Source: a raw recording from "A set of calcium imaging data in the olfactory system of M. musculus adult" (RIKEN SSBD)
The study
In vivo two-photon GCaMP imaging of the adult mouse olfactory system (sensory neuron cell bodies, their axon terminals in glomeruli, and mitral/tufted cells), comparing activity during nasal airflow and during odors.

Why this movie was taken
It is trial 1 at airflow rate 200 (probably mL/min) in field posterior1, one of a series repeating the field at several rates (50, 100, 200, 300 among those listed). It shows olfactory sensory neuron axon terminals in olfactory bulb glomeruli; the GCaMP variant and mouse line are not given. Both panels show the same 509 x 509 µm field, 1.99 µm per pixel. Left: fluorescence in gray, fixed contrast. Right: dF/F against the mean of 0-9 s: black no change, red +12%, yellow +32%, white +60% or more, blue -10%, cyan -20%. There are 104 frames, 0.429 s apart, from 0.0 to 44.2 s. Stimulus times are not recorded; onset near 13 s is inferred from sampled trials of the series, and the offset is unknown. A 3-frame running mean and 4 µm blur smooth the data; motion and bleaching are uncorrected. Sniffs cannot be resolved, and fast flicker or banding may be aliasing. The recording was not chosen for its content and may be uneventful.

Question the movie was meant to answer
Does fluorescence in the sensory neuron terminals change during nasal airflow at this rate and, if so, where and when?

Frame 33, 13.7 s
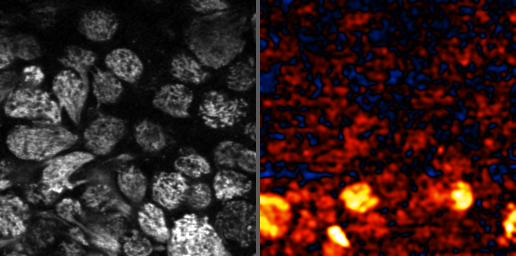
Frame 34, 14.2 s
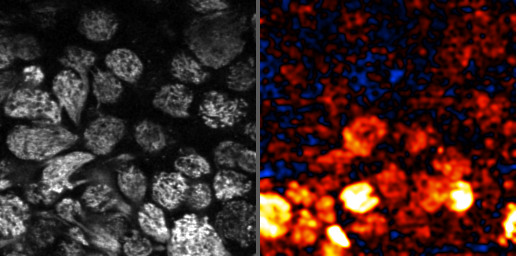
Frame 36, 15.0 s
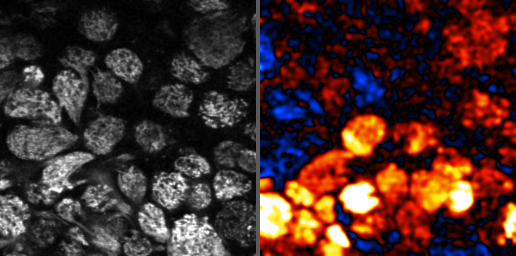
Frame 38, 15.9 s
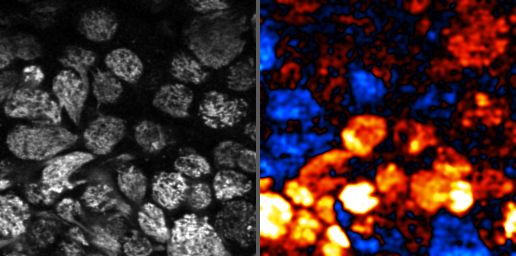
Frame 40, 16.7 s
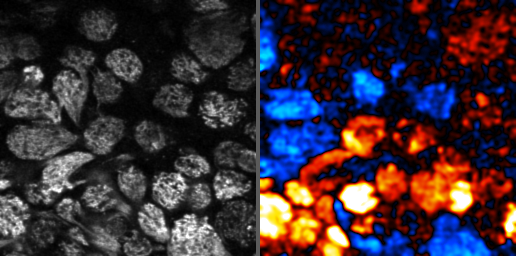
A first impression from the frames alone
Two small glomeruli start later, barely adapt and outlast stronger responders. Seen: they lag the first responders at 13.7 s, are at or near their highest level at 22.3 s while others have adapted, and still hold clear signal at 28.8-31.3 s, when the strongest early responder beside them is nearly back to rest. One tail concentrates in a small core. Known: GCaMP decay alone is usually shorter. Inference: these axons may have slow transduction, continued afterdischarge, slow calcium clearance or sensitivity to a lingering odor trace.

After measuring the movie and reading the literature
Some glomeruli fade slowly after airflow stops
When air stops flowing through a mouse's nose, the calcium signal in two small clusters of smell-nerve endings fades over about 5-10 seconds while stronger neighbouring clusters are nearly dark within a few seconds, in all four strong-airflow trials examined, and at least one other cluster does the same.

The cause cannot be settled here: there is no filtered-air, nerve-shock or flow-duration control, and flow timing (about 13 to 24 s) is inferred from the signals. What can be tested is whether the kinetics are real and repeatable. They are.

The movie shows sensory axon terminals in glomeruli during nasal airflow. Two small glomeruli at lower left, T1 and T2, rise about 0.2 s after strong neighbour S1 and 0.4-0.5 s after the earliest, barely adapt (late/early 1.05 and 1.00 against 0.75-0.81), and at 28.5-32 s keep 37% and 32% of their late level while neighbours keep -2 to 8%. All three features appear in 4 of 4 strong-flow trials in both, and in 0 of 4 for each of four strong responders.

They are not unique. Of 18 hand-placed regions, 4 show the triad in every strong trial; the other two are an edge-cut patch and a weak one. Nor is there a clear core: the tail mostly follows the response map.

Could processing produce it? The 3-frame mean blurs onset, so the lag is only roughly known, but a mean over about 1.3 s cannot make a tail of many seconds in some glomeruli only. Missing bleaching correction and slow drift lengthen T1's tail in the source movie and lift some baselines in 300_1. Lateral drift is negligible within this movie; axial shift is not excluded and may affect the bright claw beside T1. T1's far half and both halves of T2 keep the tail. Colour clipping was avoided by measuring the gray panel.

The triad may be one property. Adding a slow term to a fast glomerulus's signal improves held-out prediction of T2 in 23 of 24 comparisons, at weak flow too. For T1 it improves 17 and worsens 5, and predicts weak flow poorly. Clearance, slow transduction and transduction-driven firing remain equivalent; afterdischarge and lingering odor remain possible. At weak flow, long tails are small or absent. At rate 50 both decay slowly after the brief response, but at rate 100 T1 is no slower than S1.

The nearest paper opened, PMC8059884, reports repeatable glomerulus-specific adaptation and slow returns after odor, in glutamate input to mitral/tufted cells. PMC6597857 reports latency and duration differences in sensory terminals. What is left is the same kind of diversity at airflow offset in sensory terminals, in one field of one animal. The likely source paper (cited) was unavailable and may show it.

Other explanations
1. Activity that truly continues after offset, separate from the response kinetics (afterdischarge), about 20%. For: a fast drop followed by a slow phase; T1 does not follow one kernel at weak flow. Against: T2's tail is largely predicted by a linear slow term. The claw-shaped glomerulus stays bright, but its spatial pattern changes in the tail (correlation with baseline 0.82-0.94 in the three other strong trials), so tissue shift may contribute and I no longer count it as support.

2. Lingering odorant in the air with sensitive receptors, about 15%. For: air purity is not documented; post-odor transients are attributed elsewhere to incomplete clearance. Against: weak flow gives small or no long tails, but it also delivers less. Not testable here.

3. Neighbour contamination, axial shift or drift as main cause, about 10%. For: T1 touches the claw; baselines drift, and one control ends 0.089 up in 300_1. T2's pattern correlation with baseline falls to 0.93-0.96 in the tail (0.98-0.99 before onset), expected if active pixels stay bright but also with slight axial shift. Against: T1's half away from the claw and both T2 halves keep the tail; 15 of 16 control tails lie within 0.05 of zero.

4. Low amplitude alone, about 5%. In 27 over-split patches tail fell with amplitude (rho -0.68), but with 18 hand ROIs it does not reliably (rho -0.35, p 0.15). S9, weaker than T1 and T2, adapts and has tails of -0.04 to 0.08.

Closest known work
PMC8059884 (opened at matching passages), nearest: glutamate input to mitral/tufted cells varies by glomerulus and odor in latency, adaptation and duration, including 'prolonged increases that returned slowly to baseline after odorant offset', repeatably. Same: diverse, repeatable adaptation and offset. Differs: odor, glutamate on mitral/tufted dendrites. Left as new: slow offset in sensory axon terminals to airflow without intended odor.

PMC6597857 (opened at passages): GCaMP6f in sensory terminals, glomerulus-specific latency and duration per inhalation; some post-odor transients attributed to incomplete odor clearance. Differs: odor, single inhalations.

PMC13116878 (opened at passages): cites airflow responses in sensory axons varying by glomerulus in amplitude; no offset kinetics in passages read.

PMC7073388 (opened at passages): rise and decay times of odor responses, similar within paired TAAR glomeruli. Differs: odor only.

PMC3632605 (opened at passages): loss of OMP slows odor-evoked sensory release in vivo; a lead for mechanism only.

PMC6674558 (Spors 2006, receptor input dynamics): not in the open collection.

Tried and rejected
As full explanations: lateral drift, repeated frames, saturation, line-scan order, detector offset (largely cancels in ratios), shared background, and claw contamination of T1. Rejected parts of the finding: a distinct tail core and uniqueness of the two. Withdrawn from my first version: tail falling with amplitude (not reliable on hand ROIs) and the claw as evidence of persistent firing. Kernels from S1 or S3 without per-movie gain fitted worse. Baselines of 0-9 s and just before onset both leave a tail; the former makes the 200_1 tail larger. S8 ratios are meaningless (near-zero plateau, negative later). Ten searches found no airflow-offset kinetics by glomerulus.

